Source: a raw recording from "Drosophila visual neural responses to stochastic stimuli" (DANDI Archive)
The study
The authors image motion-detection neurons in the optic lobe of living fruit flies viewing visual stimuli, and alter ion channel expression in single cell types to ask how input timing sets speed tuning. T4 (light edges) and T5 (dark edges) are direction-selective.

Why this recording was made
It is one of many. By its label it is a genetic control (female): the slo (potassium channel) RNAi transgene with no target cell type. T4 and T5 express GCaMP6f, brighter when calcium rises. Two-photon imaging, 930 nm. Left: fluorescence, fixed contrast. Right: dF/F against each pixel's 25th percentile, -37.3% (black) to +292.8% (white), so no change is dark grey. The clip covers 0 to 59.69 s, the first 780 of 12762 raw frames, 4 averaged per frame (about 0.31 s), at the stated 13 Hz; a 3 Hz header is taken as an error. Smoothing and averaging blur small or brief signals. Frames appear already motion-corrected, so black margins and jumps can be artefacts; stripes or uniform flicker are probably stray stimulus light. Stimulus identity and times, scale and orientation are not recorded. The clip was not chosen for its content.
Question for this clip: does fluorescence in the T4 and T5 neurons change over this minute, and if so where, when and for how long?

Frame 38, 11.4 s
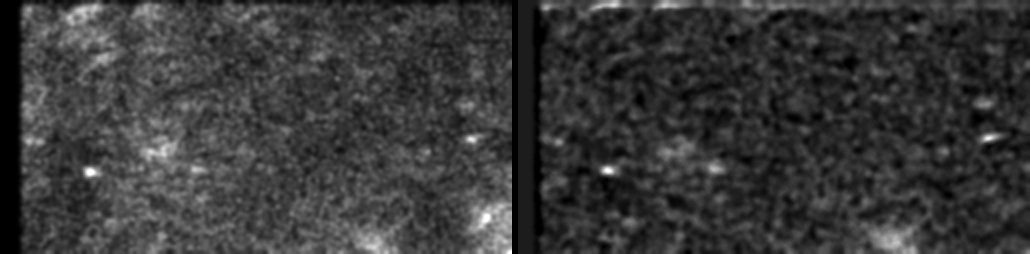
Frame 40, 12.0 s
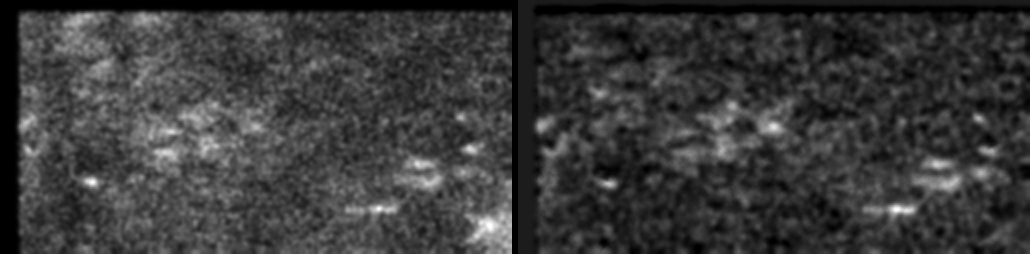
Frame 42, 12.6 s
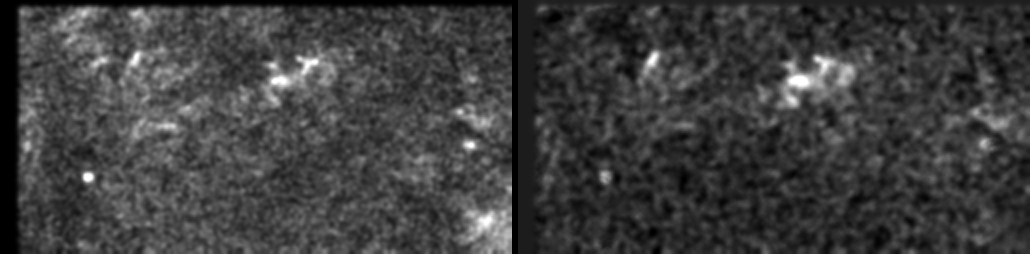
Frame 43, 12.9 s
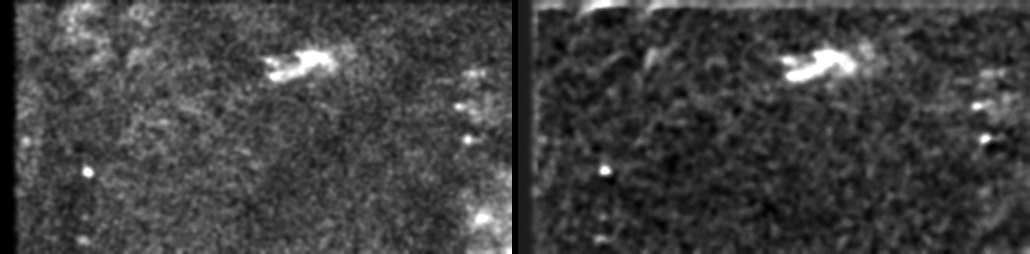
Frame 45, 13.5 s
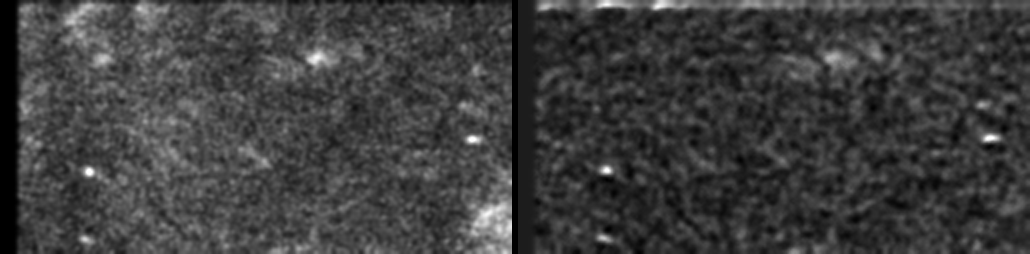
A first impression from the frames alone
The stray light may act as a built-in stimulus clock: ramps begin about every 12 s, and the responding columns fire late in ramps with upward travel and early in ramps with downward travel. The noted ramps begin near 8, 20, 31 to 32, 44 to 45 and 56 s, so they alternate brightening and dimming about every 12 s. The travelling responses fall inside them. When activity moves toward the upper edge (11.1 to 13.8 s, 23.7 to 24.3 s) it comes about 3 to 4 s after ramp onset. When it moves toward the lower edge (32.9 to 35.1 s, 46.5 to 47.4 s) it comes about 1 to 2 s after onset. Uniform dimming or brightening would not predict this direction-dependent delay. An edge that gradually fills or clears the display would, if the imaged columns look at a point off the sweep's centre. A proposed order is light edge one way, dark edge the same way, light edge back, dark edge back, for a 48 s cycle. This is inference, since no stimulus log is available and ramp onsets are read only to about 1 s.

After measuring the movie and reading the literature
Stray display light marks a timed visual stimulus
Stray light in all six recordings opened brightens or dims about every 12 seconds in step, and in three of them bands of nerve activity cross the image one way and later back, as light and dark edges sweeping across a display would make them do.

What could not be shown comes first. There is no stimulus log, only the first minute can be seen, and the source paper could not be opened. A test of whether the ramp shapes reverse with the sweep was inconclusive. The stimulus is therefore inferred.

T4 and T5 cells respond when an edge crosses their small patch of view, and neighbours look at neighbouring patches. A sweeping edge should draw a band of activity across the image; the returning edge should draw it backwards.

The firmest result is the clock. In 6 of 6 movies the background brightens and dims alternately about every 12 s, aligned to the main clip within 0.3 s. Mean correlation between movies is 0.82; shuffled timing never exceeded 0.53. Stray display light is the likely source, though nerve-response light adds bumps.

The main clip has two measurable waves inside brightening ramps: upward at 11.1-13.5 s and downward at 33.5-35.1 s. Both are ordered in raw fluorescence as well as in dF/F, so the baseline calculation did not make them. Averaging blurs timing but cannot create travel. The two dimming-phase responses are brief spots, one barely above control, whose travel is not confirmed; the later one also comes 2.5-3.4 s after its ramp starts, not 1-2 s.

Ordered up-then-down pairs occur in 3 of 6 movies, all slo RNAi controls. All four waves are ordered in 1 of 6. In other4 neither bright-phase wave is ordered, in other5 they are not clean, and in other6 only the first is found.

The first reader's delay rule needs restating. Upward responses come later in median in 5 of 6 movies, but in the main clip the delay depends on row: both directions take about 3.4 s at the bottom and diverge upward. In the three ordered flies the two delays add up to 6.7-6.9 s at every row, more tightly than chance (p 0.001, 0.042, 0.0004). In other4 and other5 the bright-pair sums are not tighter than chance. Equal and opposite travel alone gives a constant sum, so this supports a there-and-back sweep without identifying an edge.

The main clip's last frame best matches the frame 48.0 s earlier, but 48.0 s is the best lag in only 2 of 6 movies. I put sweeping edges at 0.88 and the exact order, light, dark, light back, dark back, at 0.65. Polarity, speed and T4 versus T5 are untested.

The nearest paper I opened, PMC8769539, sweeps light and dark edges past T4/T5 cells and uses response timing to find receptive fields; PMC13211874 starts T4/T5 recordings with such edges. This is ordinary stimulus-following. What remains is a practical way to recover stimulus times.

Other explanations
1) Full-field ramps with unrelated waves (about 0.05). For: background nearly uniform; 3 of 6 flies lack an ordered pair. Against: wave direction reverses at the same clock times in 3 of 3 flies with ordered pairs.
2) Another moving stimulus on the same clock, e.g. wide bars or another order of polarity and direction (about 0.07 for non-edges). Not excluded; the background level that holds for about 6 s favours edges that fill and clear (inference).
3) Direction-dependent latency in the cells (about 0.02). Against: in main, delays are equal at the bottom and diverge with row. Tested in one fly only.
4) Background is partly neuropil GCaMP (about 0.1 as a contribution). For: bumps at responses near 12-14 and 33-35 s. Against: about 7 s plateaus, darkest pixels follow too.
5) Drift, bleaching or processing (about 0.01). Fixed side spots and dF/F margins are drift artefacts. Waves persist in raw fluorescence in main, other2 (second wave) and other3 (3 of 4 at p<0.05), so the percentile baseline did not make them; averaging 4 frames blurs but cannot create ordered travel.

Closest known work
Nearest: PMC8769539 (opened): T4/T5 GCaMP6f, full-contrast ON and OFF edges at 20 deg/s across the screen, receptive-field centres found by back-projection of response times after lag correction. Same: full-screen edges and timing used to locate receptive fields. Differs: known stimulus, pseudo-random order, no stray-light clock.
PMC13211874 (opened): T4/T5 recordings always began with ON and OFF edges in four directions for cell selection. Differs: set-up, no stray-light timing.
PMC7899518 (opened): stray light in multiphoton images, treated as background to remove.
PMC5047565 (opened): T4/T5 maps with gratings. PMC8371135 (opened): passages returned did not describe moving edges. PMC5582866: title and abstract only.
Left as new: only the use of stray light to recover missing stimulus times in this archive.

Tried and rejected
Per-ramp onset fits: unstable in other2 and other4. Mirror symmetry of ramp shapes: inconclusive except in other5. Response-masked background: drifts in other6 and other3. Band test of the dimming-phase events in main: 0 bands in dF/F, at most 1 in raw, although the same test finds both in other3. Constant sums as general proof: failed in the bright pairs of other4 and other5. 48.0 s match as general proof: best lag in only 2 of 6. Full-length folding: data not available.

